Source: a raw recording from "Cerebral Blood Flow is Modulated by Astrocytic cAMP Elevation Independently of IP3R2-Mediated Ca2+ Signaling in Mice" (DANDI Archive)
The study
Astrocytes wrap the brain's blood vessels. The authors ask whether a rise in astrocyte cAMP changes vessel diameter, and whether this needs calcium release through the IP3 receptor IP3R2. In test mice, cortical astrocytes express bPAC, an enzyme that makes cAMP under blue light.

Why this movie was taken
It is one of many recordings and belongs to the control group compared with bPAC mice. The mouse is female, 12 weeks old and awake; the metadata list an Itpr2 (IP3R2) line, but whether this animal is a knockout is unclear. Somatosensory cortex is seen from above with a one-photon macroscope. Albumin-mScarlet labels plasma, so vessels are bright. Left: fluorescence. Right: smoothed change from the first 14 s (grey none, white brighter, black dimmer, ±5%). Bright lines along both walls mean widening, dark lines narrowing; one of each means movement. Blue light is on from 14.2 to 15.2 s, and its leak can dim all vessels. The clip runs 0 to 89.4 s, 150 frames about 0.6 s apart, each averaging three raw frames. It is an excerpt of a longer recording. Small shifts and broad brightness changes were corrected; even brightening may reflect background bleaching. Scale not recorded.

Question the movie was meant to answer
In a control mouse, do surface vessels change diameter around or after the blue-light pulse, and if so which, when and in which direction?

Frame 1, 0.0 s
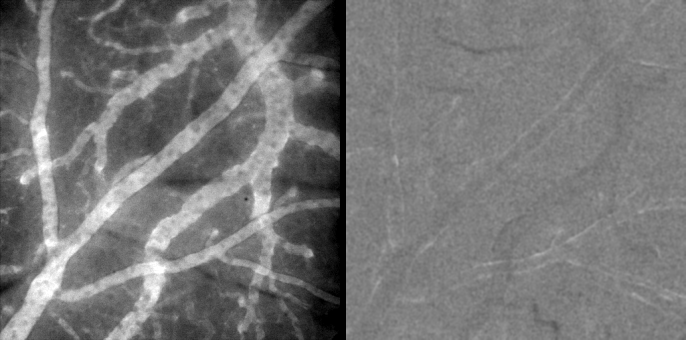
These are the surface vessels of an awake mouse's somatosensory cortex, their plasma filled with albumin-mScarlet. From their shape, the straight, smooth-walled diagonal trunk, with its branch crossing the lower field and the long vessel joining it on the left, is probably a pial arterial tree; the broader, uneven, mottled vessels it crosses are probably veins. Arteries are ringed by smooth muscle, whose contraction sets their diameter and so the cortical blood supply; veins have little muscle and mostly follow pressure and volume passively. In other work, neurons, arousal-linked noradrenaline and astrocytes, whose endfeet contact vessels within the cortex, all influence that muscle tone. The study asks whether astrocyte cAMP does too; as a control, this animal should show what light and the awake state do without bPAC-made cAMP.

No light has been given yet, but the arterial tone is already not steady. Paired bright lines along the walls of the diagonal trunk and, more strongly, the lower branch show that these vessels are slightly wider than their own 14 s average, while the large vein shows only a faint darkening without a clear wall pair. This is probably spontaneous vasomotion or an arousal- or movement-linked dilation, so any later response must be judged against a shifting baseline.

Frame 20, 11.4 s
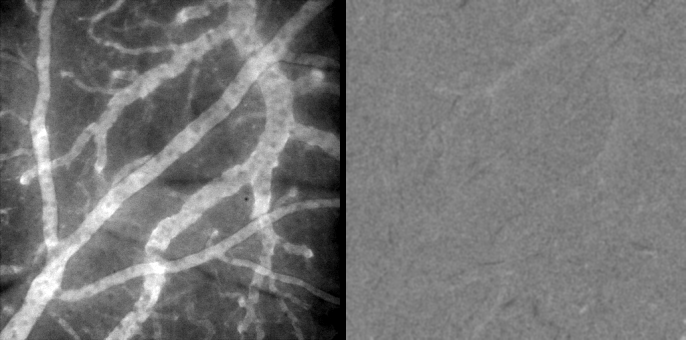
The arteries let go of their early slight dilation within about 2 s, but their tone keeps wavering. The paired wall lines on the trunk and lower branch are gone by 1.8 s. At 9.0 s dark lines run along both walls of the trunk, the left vessel, the lower branches and their side twig, so the arteries narrow briefly: about 4% in the lower branches and 1.5% in the larger vessels. They recover by 10.2 s, when the lower branches are about 2% wide, and lie near average at 11.4 s. The veins keep their calibre throughout. This fits small, brief swings in smooth-muscle tone, strongest in the smaller arteries, although pressure pulsation could contribute.

The lumens fluctuate too, without paired wall lines. The arteries dim at 7.2 s, with a weaker venous dip, and the large veins dim most at 7.8 s, one frame later, then turn slightly bright by 8.4 to 9.0 s. That suggests changing blood content rather than venous calibre, perhaps more red cells displacing labelled plasma and absorbing light. A small winding vessel at the lower edge also flickers, perhaps as its red-cell flow varies. With no blue light yet, these swings set the background a real response must exceed.

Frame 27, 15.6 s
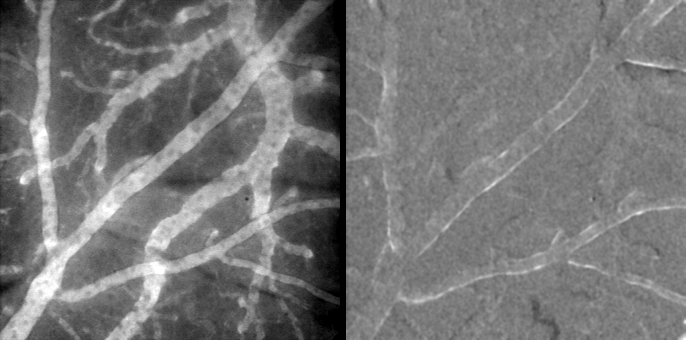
The arteries are now clearly wider than their pre-light average, just after the blue pulse ended. At 15.6 s bright lines run along both walls of the diagonal trunk, the lower branches and the left vessel. The trunk is about 4% wider, the left vessel about 3% and the lower branches about 8%, while the large veins keep their calibre. A side vessel at upper right has one bright and one dark wall, so some tissue shift is mixed in. The brain probably jolted at 15.0 s, when edges turned jagged everywhere.

The cause is not yet clear. The tree also widened before the light, at 13.2 s, by about 2% in the larger arteries and 4% in the branches, and was back near average by 14.4 s; the new widening is about twice that. A startle or movement could relax arterial muscle within about a second: in other awake mice, arterioles begin to dilate about 0.6 s after running starts (PMC7556878). Blue light itself is another candidate, since light trains dilated arterioles but not veins in mice without light-sensitive proteins (PMC5290324). Without bPAC, light-made astrocyte cAMP should not explain it. The veins dimmed at 12.6 and 15.0 s, each time one frame after the arteries and without narrowing.

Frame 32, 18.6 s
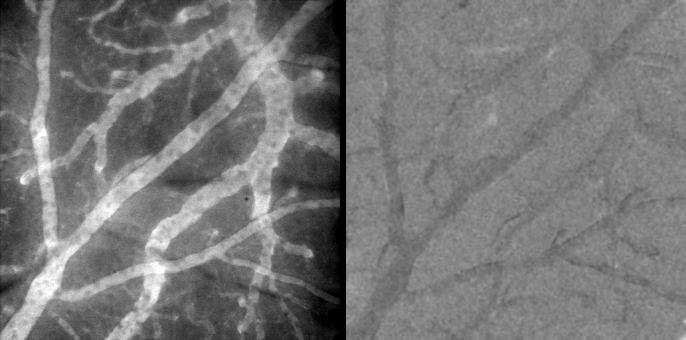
The arteries hold their post-pulse widening for about 2 s and then regain tone. From 15.6 to 17.4 s the trunk stays 2 to 4% wide and the lower branches 4 to 8%, with a dip at 16.8 s and a partial return at 17.4 s. At 18.0 s little more than 1% is left in either, and at 18.6 s the whole tree is back near or slightly below its pre-light width. Tissue displacement adds to the picture, since the trunk's lower wall dominates and the side vessel at upper right keeps opposed walls until 18.0 s. But displacement alone would not move both walls outward in the trunk, left vessel and branches together while the veins keep their width. A short relaxation of arterial muscle is therefore the better reading, whether started by movement, startle or light.

At 18.6 s the arterial lumens also dim. Blue-light leak cannot explain this, as the pulse is over and the veins dim much less. The arteries may be carrying less plasma per volume, or lie slightly shallower.

The veins brighten at 16.2 s and dim at 17.4 s without calibre change. A brief arterial dilation follows the pulse, but no sustained one.

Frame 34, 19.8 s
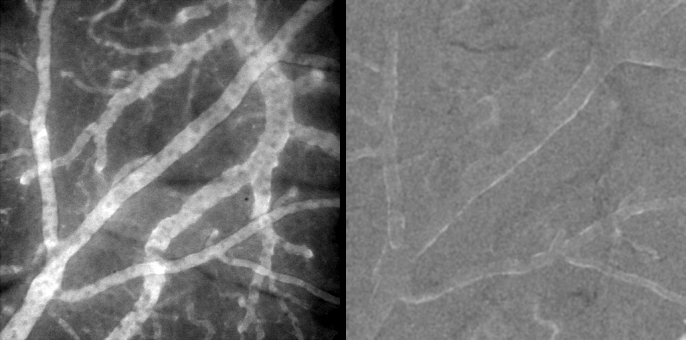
The arteries swing from dimmed to slightly wide within 1.2 s, while the veins take a separate dip. By 19.8 s, bright lines run along both walls of the left vessel and parts of the lower branches. The trunk brightens mainly along its lower wall, and the side vessel at upper right again has one bright and one dark wall, so a small widening is mixed with tissue shift.

At 19.2 s the large veins darken through the whole lumen without a clear wall pair, then mostly recover, which still suggests a passing change in red-cell content rather than narrowing. This dip follows the arterial dimming by one frame, as at 12.0 to 12.6 s. It could be blood crossing the capillary bed, but undersampled heartbeat could give the same order.

Because the arterial signal reverses so fast, and did so before the light, this is probably pulsation or movement rather than slow muscle relaxation driven by the pulse.

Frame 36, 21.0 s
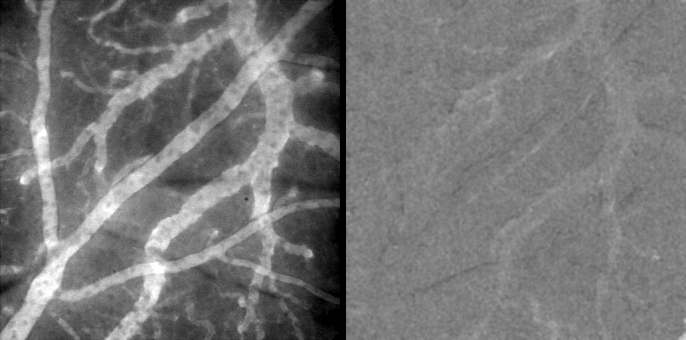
The arteries give up their brief widening again, about 6 s after the pulse, while the veins brighten. The lower branches and left vessel lose most of their paired wall lines by 20.4 s. The trunk's lower wall stays bright until then and fades to fragments by 21.0 s, when its upper wall is faintly dark and a thin dark edge marks part of the lower branch. The opposed walls of the upper-right side vessel fade on the same schedule, so the trunk's lingering line was probably mostly tissue shift that then settled.

The large veins go from slightly dim to faintly bright through the whole lumen at 20.4 s and stay so at 21.0 s, without clear wall pairs. They may carry more plasma per volume, or be slightly deeper with blood, which this depth-blurred view would show as brightness. Venous brightening following arterial widening repeats the earlier order, but undersampled heartbeat still fits. A lasting light-driven dilation is not supported so far.

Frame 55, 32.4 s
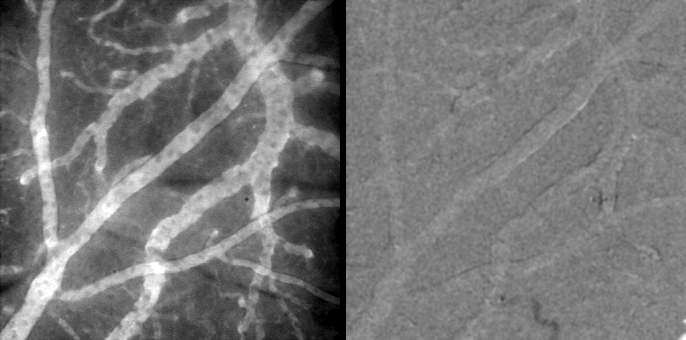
The arteries show no late dilation 7 to 17 s after the pulse. The trunk and lower branch never regain paired bright walls; instead, thin dark edges appear mainly on their upper sides by 26.4 s. By 32.4 s the trunk has a dark upper wall and a bright lower one, the lower branch looks similar, and the large vein also has a dark upper edge. Artery and vein sharing this one-sided pattern suggests small tissue displacement, although slight narrowing of the lower branch cannot be excluded.

At 28.8 s arteries and veins brighten together through their lumens, then fade by 30.6 s; the arteries partly brighten again by 32.4 s. Such reversals fit passing changes in focus or plasma content better than a sustained calibre change.

The small winding vessel at the lower edge stays dark from 22.8 s, most extensively around 26.4 to 28.8 s, then partly recovers. Because its neighbours do not follow, red cells have probably crowded or slowed locally, displacing plasma.

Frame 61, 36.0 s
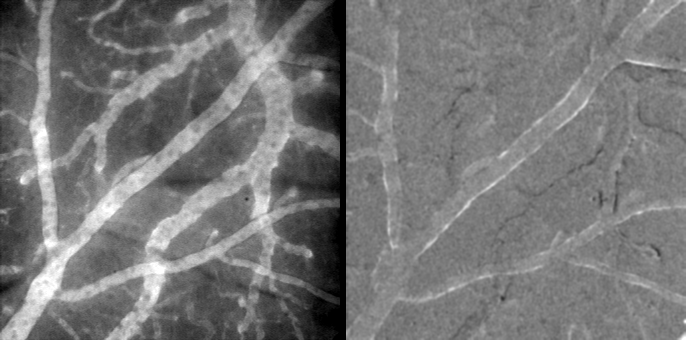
The arteries widen together, about 21 s after the light pulse. By 36.0 s paired bright lines run along both walls of the diagonal trunk, the lower branches and the left vessel with its side twigs: the trunk and left vessel are about 4% wider than before the light, and the lower branches about 6%. For the trunk and left vessel this is the strongest widening so far; the lower branches were wider just after the pulse. The large veins show no such pair and if anything measure slightly narrow, so displacement alone does not explain it. Some shift remains: the upper-right side vessel again has one bright and one dark wall.

First, at 33.0 to 33.6 s, arteries and veins both measured about 1 to 3% narrow, probably mostly focus or shift because both share it. The widening starts weakly at 34.2 s, then strengthens just after edges turn jagged at 35.4 s, when the mouse probably moved. The same order, jolt then widening, occurred at 15.0 to 15.6 s. Arousal or movement relaxing arterial muscle is a likelier cause here than the distant light pulse, and the delay of about 0.6 s matches arteriole dilation at running onset in other awake mice (PMC7556878).

The small winding vessel at the lower edge briefly turns bright at 34.8 s, so plasma probably refilled it as crowded red cells cleared.

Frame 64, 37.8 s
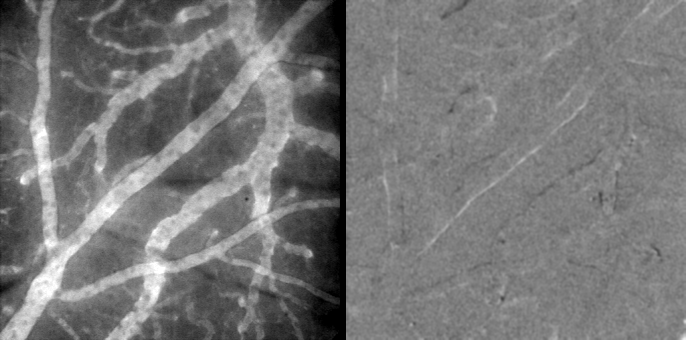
The arteries are losing their dilation, the smaller branches ahead of the trunk. The trunk peaks at 36.6 s, about 5% wide, and still keeps roughly half of that at 37.8 s; the left vessel falls in step. The lower branch is about 5% wide at 36.6 s, 3% at 37.2 s and back at its pre-light width by 37.8 s, with a thin dark edge along part of its upper wall. This was a brief event, 21 to 23 s after the light pulse, and not a lasting response to it.

The trunk's lower wall and one wall of the left vessel stay bright longest, with only weak partners, so some tissue displacement remains mixed with the residual widening. The upper-right side vessel's opposed walls fade, so the brain is partly settling back.

The decline runs over several frames, as after the pulse. That fits arterial muscle regaining tone after a short arousal- or movement-linked relaxation, although a passing pressure rise could look similar. The large veins brighten faintly at 36.6 s, then fade, without clear paired walls.

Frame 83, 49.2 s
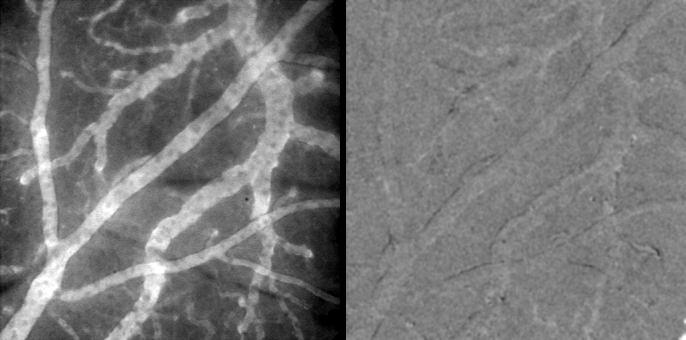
The arteries finish regaining tone by 39.6 s and show no further strong dilation; they then dip slightly. At 41.4 s thin dark lines run along much of the lower branch and its side twig, with broken ones on the trunk and at its junction with the left vessel: the branches are about 3% narrow and the larger arteries about 1.5 to 2%. Smooth muscle may briefly overshoot as it regains tone, but the dip is mostly over by 42.6 s, so a pressure or pulsation dip is equally possible.

At 45.6 to 46.2 s the arterial tree brightens through its lumen, and the large veins follow, strongest at 46.8 s. The lower branches widen slightly with it, by 2 to 3% at 46.2 s and again at 48.0 s, while the trunk stays near its pre-light width. So small changes in branch tone accompany the change in blood signal, which may itself reflect plasma content or focus. By 49.2 s the trunk, lower branch and large vein share darker upper edges, as at 32.4 s, favouring slight tissue shift.

The small winding vessel is bright at 41.4 s, near neutral at 45.0 to 46.2 s and bright again at 46.8 to 47.4 s, consistent with intermittent red-cell flow. No lasting calibre change is visible 34 s after the pulse.

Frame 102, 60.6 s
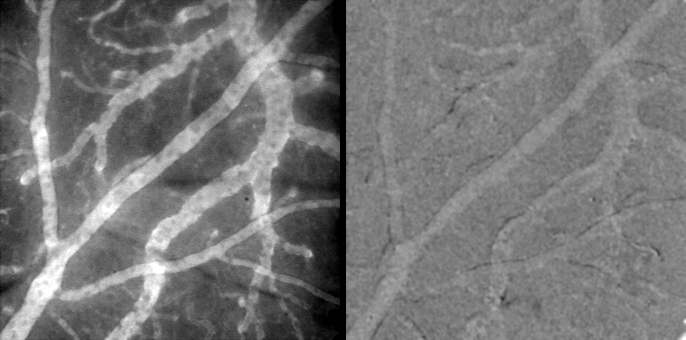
The arteries widen briefly near 51.6 s, 36 s after the pulse, then lie at or slightly below their pre-light width. At 51.6 s the left vessel and lower branches are about 3% wide and the trunk about 2%; the trunk's lower wall leads, so a shift adds to it, and the widening is gone by 52.8 s. The large veins brighten without widening at 52.2 s, one frame after the arteries.

From 52.8 to 60.6 s the arteries measure on average about 1 to 1.5% narrow. The veins read about half as much, so part of this is probably focus or shift, and only slight constriction is possible. Dark upper edges on the lower branch, large vein and parts of the trunk come and go without clear dark partners, which also points to displacement. Meanwhile the trunk and left vessel stay brighter through their lumens, weaken a little around 57.0 to 58.8 s and strengthen by 60.6 s; the large veins brighten more weakly. Slow bleaching of surrounding tissue could contribute, but the waxing and waning also suggests plasma content or focus.

The small winding vessel turns dark by 51.0 s, stays so through about 59.4 s and is near neutral by 60.6 s. This second local episode again fits red cells crowding or slowing there, then plasma returning, although its cause is unknown.

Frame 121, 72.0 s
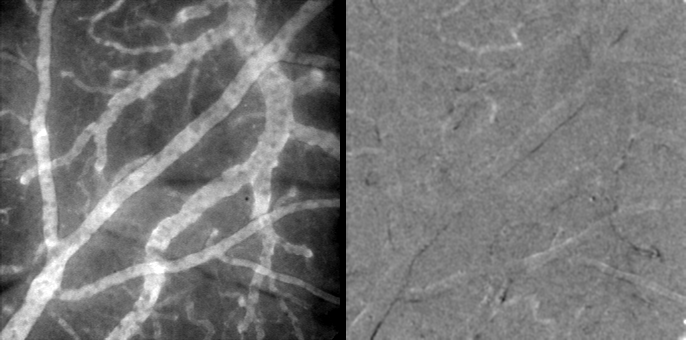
The arteries swing between slight narrowing and small, brief widening 47 to 57 s after the pulse, without a lasting change. At 61.8 to 62.4 s they are about 2 to 3% narrow, with dark edges along the lower branch and its side twig, although the veins share about 1% of this. At 63.6 s the whole tree widens for one frame, by about 4% in the lower branches and 2% in the trunk and left vessel. The branches reach about 4% again at 67.8 s, dip at 70.2 s and begin to widen at 72.0 s. The large veins never widen. The smaller arteries thus vary most, which fits small changes in muscle tone or pressure pulsation around a stable mean.

The trunk's lumen brightening fades by 70.2 to 72.0 s, so steady background bleaching cannot be its main cause; plasma content or focus is likelier. The veins brighten clearly at 64.2 to 64.8 s, just after the arterial pulse of widening. The trunk's dark edge has moved to its lower wall, with a brighter upper wall at 66.0 to 68.4 s, so the tissue has probably shifted slightly the other way.

The small winding vessel is dark at 63.6 to 64.2 s, recovers by 66.6 s, is bright at 70.2 s, then weaker. This third dark episode since the pulse supports intermittent red-cell flow, independent of the arteries.

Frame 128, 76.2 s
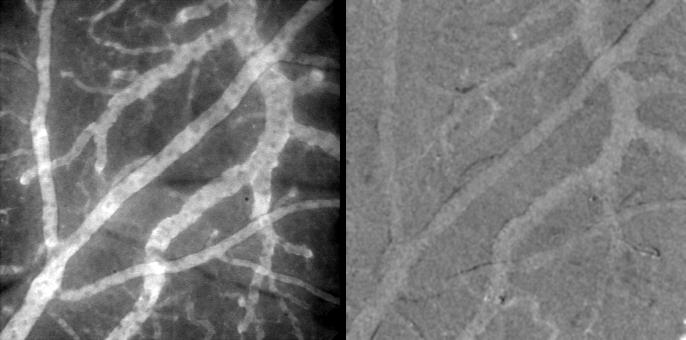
The smaller arteries widen for several seconds, 57 to 60 s after the pulse, while the trunk hardly changes. From 72.6 to 75.6 s the lower branches stay about 3 to 5% wide and the left vessel about 2%, but the trunk averages only 0.5% and the veins none. The branch's bright upper wall is stronger than its lower one, so a shift is mixed in. By 76.2 s the branches are back at or just below their pre-light width. Muscle in the smaller vessels probably relaxed locally; the late onset makes a direct light effect unlikely.

The blood signal rises over the same seconds. The trunk brightens through its lumen at 72.6 s and the large veins follow at 73.2 s; the arteries brighten again at 75.6 s and the veins reach their strongest, most even brightening at 76.2 s. The veins again follow by one frame, as they have since before the light, which fits a change in plasma content passing from arteries to veins, though undersampled pulsation is not excluded. The veins lack paired wall lines, so passive distension is not evident. Because the tree was nearly neutral at 72.0 s, slow background bleaching cannot explain the speed.

The trunk's dark edge returns to its upper side at 76.2 s as the tissue shifts back. The small winding vessel brightens from 75.6 s, probably as plasma refills it again.

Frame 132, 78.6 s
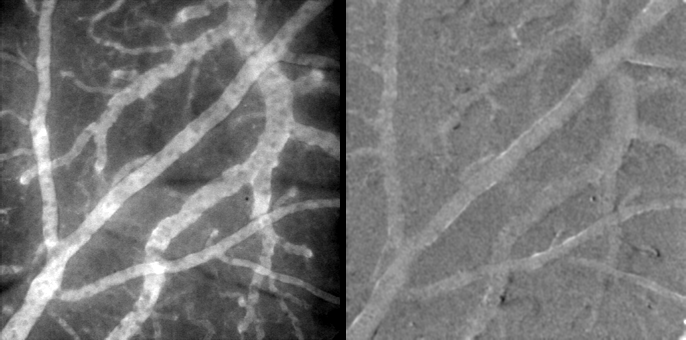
The arteries begin to widen again, about 63 s after the pulse, over roughly 1.8 s. At 76.8 s thin dark edges along the trunk and lower branch suggest slight narrowing or displacement. The lumens brighten from 77.4 s, and by 78.6 s strong lines mark the upper walls of the trunk and mid-lower branch, with weaker, broken partners below.

Some of this is tissue shift. The large vein now has a darker lower-right edge, and the upper-right side vessel has opposed bright and dark walls. But a pure shift in that direction should also darken the arteries' lower walls, so a small dilation is probably mixed in. The veins dim by 77.4 s and partly recover without clear widening.

Smooth muscle may be relaxing through spontaneous vasomotion or arousal, although no clear jolt precedes this rise, unlike at 36.0 s. Pulsation remains possible until it persists. The long delay makes a direct light effect unlikely.

The small winding vessel loses its brightness by 77.4 s and dips dark locally at 78.0 s, consistent with intermittent red-cell flow.

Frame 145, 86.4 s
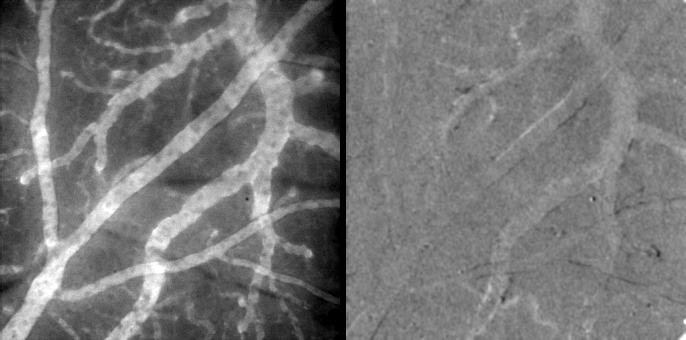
The arteries go through their largest dilation of the movie so far, peaking near 79.8 s, about 65 s after the pulse, and then regain tone. At the peak the trunk is about 7% wider than before the light, the lower branches about 9% and the left vessel about 10%, with bright lines on both walls, while the large veins show no such pair. The lower branches fade first, to about 3% at 81.0 s and 1% at 81.6 s, with a small rebound at 82.2 s. The trunk and left vessel still hold 3 to 4% at 82.8 s and are nearly neutral at 84.0 s. The same order followed the 36.0 s event, which supports brief, coordinated smooth-muscle relaxation, probably spontaneous or arousal-linked, rather than single-frame pulsation. Its delay and reversal argue against a direct light effect.

The arteries then widen once more, by about 3 to 4% at 85.2 s, as their lumens and, one frame later, the veins' lumens brighten. By 86.4 s the arteries are back at pre-light width and dim while the veins stay bright. The trunk's bright upper and dark lower walls then indicate a slight shift, while thin dark edges on the lower branches allow slight narrowing.

The small winding vessel is bright from 82.8 s onward, probably plasma-rich again.

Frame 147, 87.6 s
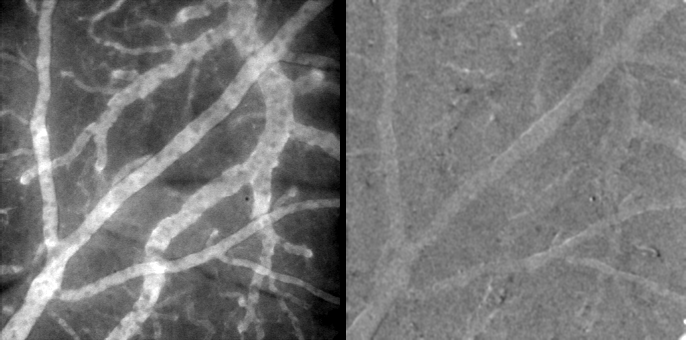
The arteries swing back to a brighter plasma signal within one frame, while the veins lose theirs, so the two sides of the circulation again change out of step. The large veins, bright since 85.2 s, fade to near neutral at 87.0 s, when the arteries are still near average with thin dark edges on the lower branches. By 87.6 s the trunk, left vessel and lower branches brighten together through their lumens. The arteries last brightened at 84.6 to 85.2 s and the veins one frame later, and this fixed order argues against whole-field focus drift or background bleaching, which should affect both together. It probably reflects plasma or red-cell content passing from arteries to veins. Undersampled heartbeat or breathing is not excluded, but its apparent order should not stay fixed if the rate drifts.

The lower branches are about 3% wide at 87.6 s, a small change like their earlier fluctuations, while the trunk and left vessel stay within about 0.5% of their pre-light width. The trunk's dark lower wall has faded, so slight displacement is probably easing.

The small winding vessel loses its brightness by 87.0 s, ending its plasma-rich spell. At 72 s after the pulse, no sustained light response has appeared.

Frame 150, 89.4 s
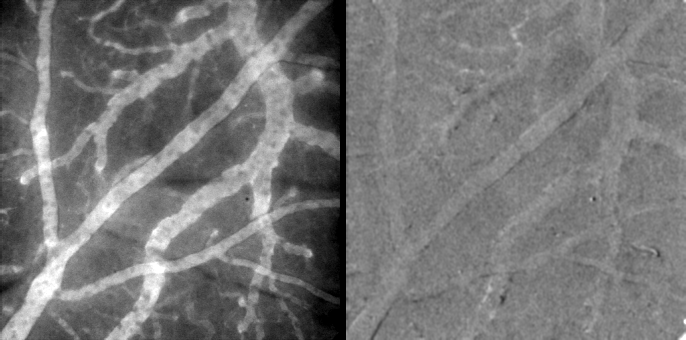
The arteries and veins repeat their out-of-step fluctuation to the end, without a new lasting calibre change. The large veins brighten through their lumens at 88.2 s, one frame after the arteries, and stay bright at 88.8 s as the trunk and lower branch fade. By 89.4 s the trunk is brighter again while the veins weaken. The constant order, arteries first, probably reflects blood of changing plasma content passing through, although undersampled pulsation is not excluded.

The lower branches reach about 4% wide at 88.2 s and return to their pre-light width by 88.8 s, while the trunk stays within 1%. The trunk's bright upper wall at 88.2 s gives way to a dark lower wall, which lengthens by 89.4 s, and the large vein is also dark along its lower-right edge, so the tissue has probably shifted slightly again.

Over 74 s after the pulse, the arteries dilated clearly but briefly three times: just after the light, near 36 s and near 80 s. The veins showed no clear widening. The later two fit spontaneous or arousal-linked changes in muscle tone. The first could have been triggered by the light, by a startle or by the movement seen at 15.0 s; one trial cannot separate these, but it ended within about 3 s, so there is no sustained light response.

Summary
Pial arteries set cortical blood supply through smooth-muscle tone, while veins mostly follow pressure and volume passively. Vessel identities here are inferred from shape, and only the presumed arteries clearly changed width. They were already unsteady before light: the lower branches narrowed about 4% at 9.0 s and widened about 4% at 13.2 s, the trunk about 1.5% each way. Just after the pulse, at 15.6 s, the whole tree widened (trunk about 4%, left vessel 3%, lower branches 8%), stayed wide for about 2 s and was back by 18.6 s. Similar coordinated dilations peaked near 36.0 to 36.6 s (4 to 6%), after a probable movement, and near 79.8 s (7 to 10%) without an obvious jolt; each faded within about 3 to 4 s. Arousal, movement or spontaneous vasomotion probably relaxed the muscle. Smaller widenings came at 51.6, 63.6 and 72.6 to 75.6 s, the last mainly in the branches. The large veins changed brightness through their lumens, as at 76.2 s, without clear widening. One-sided wall lines, as at 32.4 s, mostly reflected displacement.

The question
Yes, the arteries (trunk, left vessel and lower branches) changed: they widened by 3 to 8% at 15.6 s, 0.4 s after the pulse ended, and returned within about 3 s. This was about twice the largest pre-light widening. The cause is open, because edges also jolted at 15.0 s. Three other control recordings, one from the same mouse, also show arteries or artery-like vessels widening about 16 s into the clip, by about 2 to 8%, the smallest within reach of baseline fluctuation. So the pulse probably does evoke a brief dilation without bPAC, through startle, sensory arousal or light itself; blue light dilates arterioles but not veins in mice without light-sensitive proteins (PMC5290324). Dilations near 36 and 80 s came too late for a direct light effect. No sustained widening or constriction appeared; dips of 2 to 3% at 41.4 and 61.8 s were brief. The large veins showed no clear calibre change. One trial without a no-light comparison cannot settle the cause.

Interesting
First, brightness in the veins follows that in the arteries by one frame, 0.6 s, throughout the movie (correlation about 0.7). I am fairly sure of the order, less of its cause. Plasma or red-cell content passing from arteries to veins is likeliest; undersampled heartbeat or breathing should be weakened by the averaging and should not keep a fixed order. Faster imaging with heartbeat and breathing recorded would separate them.

Second, the small winding vessel at the lower edge repeatedly went dark (about 10 to 18, 22.8 to 32.4, 51.0 to 59.4 and 64.2 s) and refilled, largely independently of the arteries; the first episode began before the light. Red cells may intermittently crowd or slow there. I am moderately sure, as focus could contribute; two-photon line scans of red-cell flux would test it.

Third, the smaller arteries are more restless than the trunk. The lower branches fluctuated more than twice as much before light, widened largely without the trunk at 72.6 to 75.6 s, and lost the two later dilations first (37.8 and 81.6 s). Smaller arteries may react and regain tone faster, but few events make this tentative. Measuring diameters across many events, with pupil size and movement recorded, would test it and any arousal link.

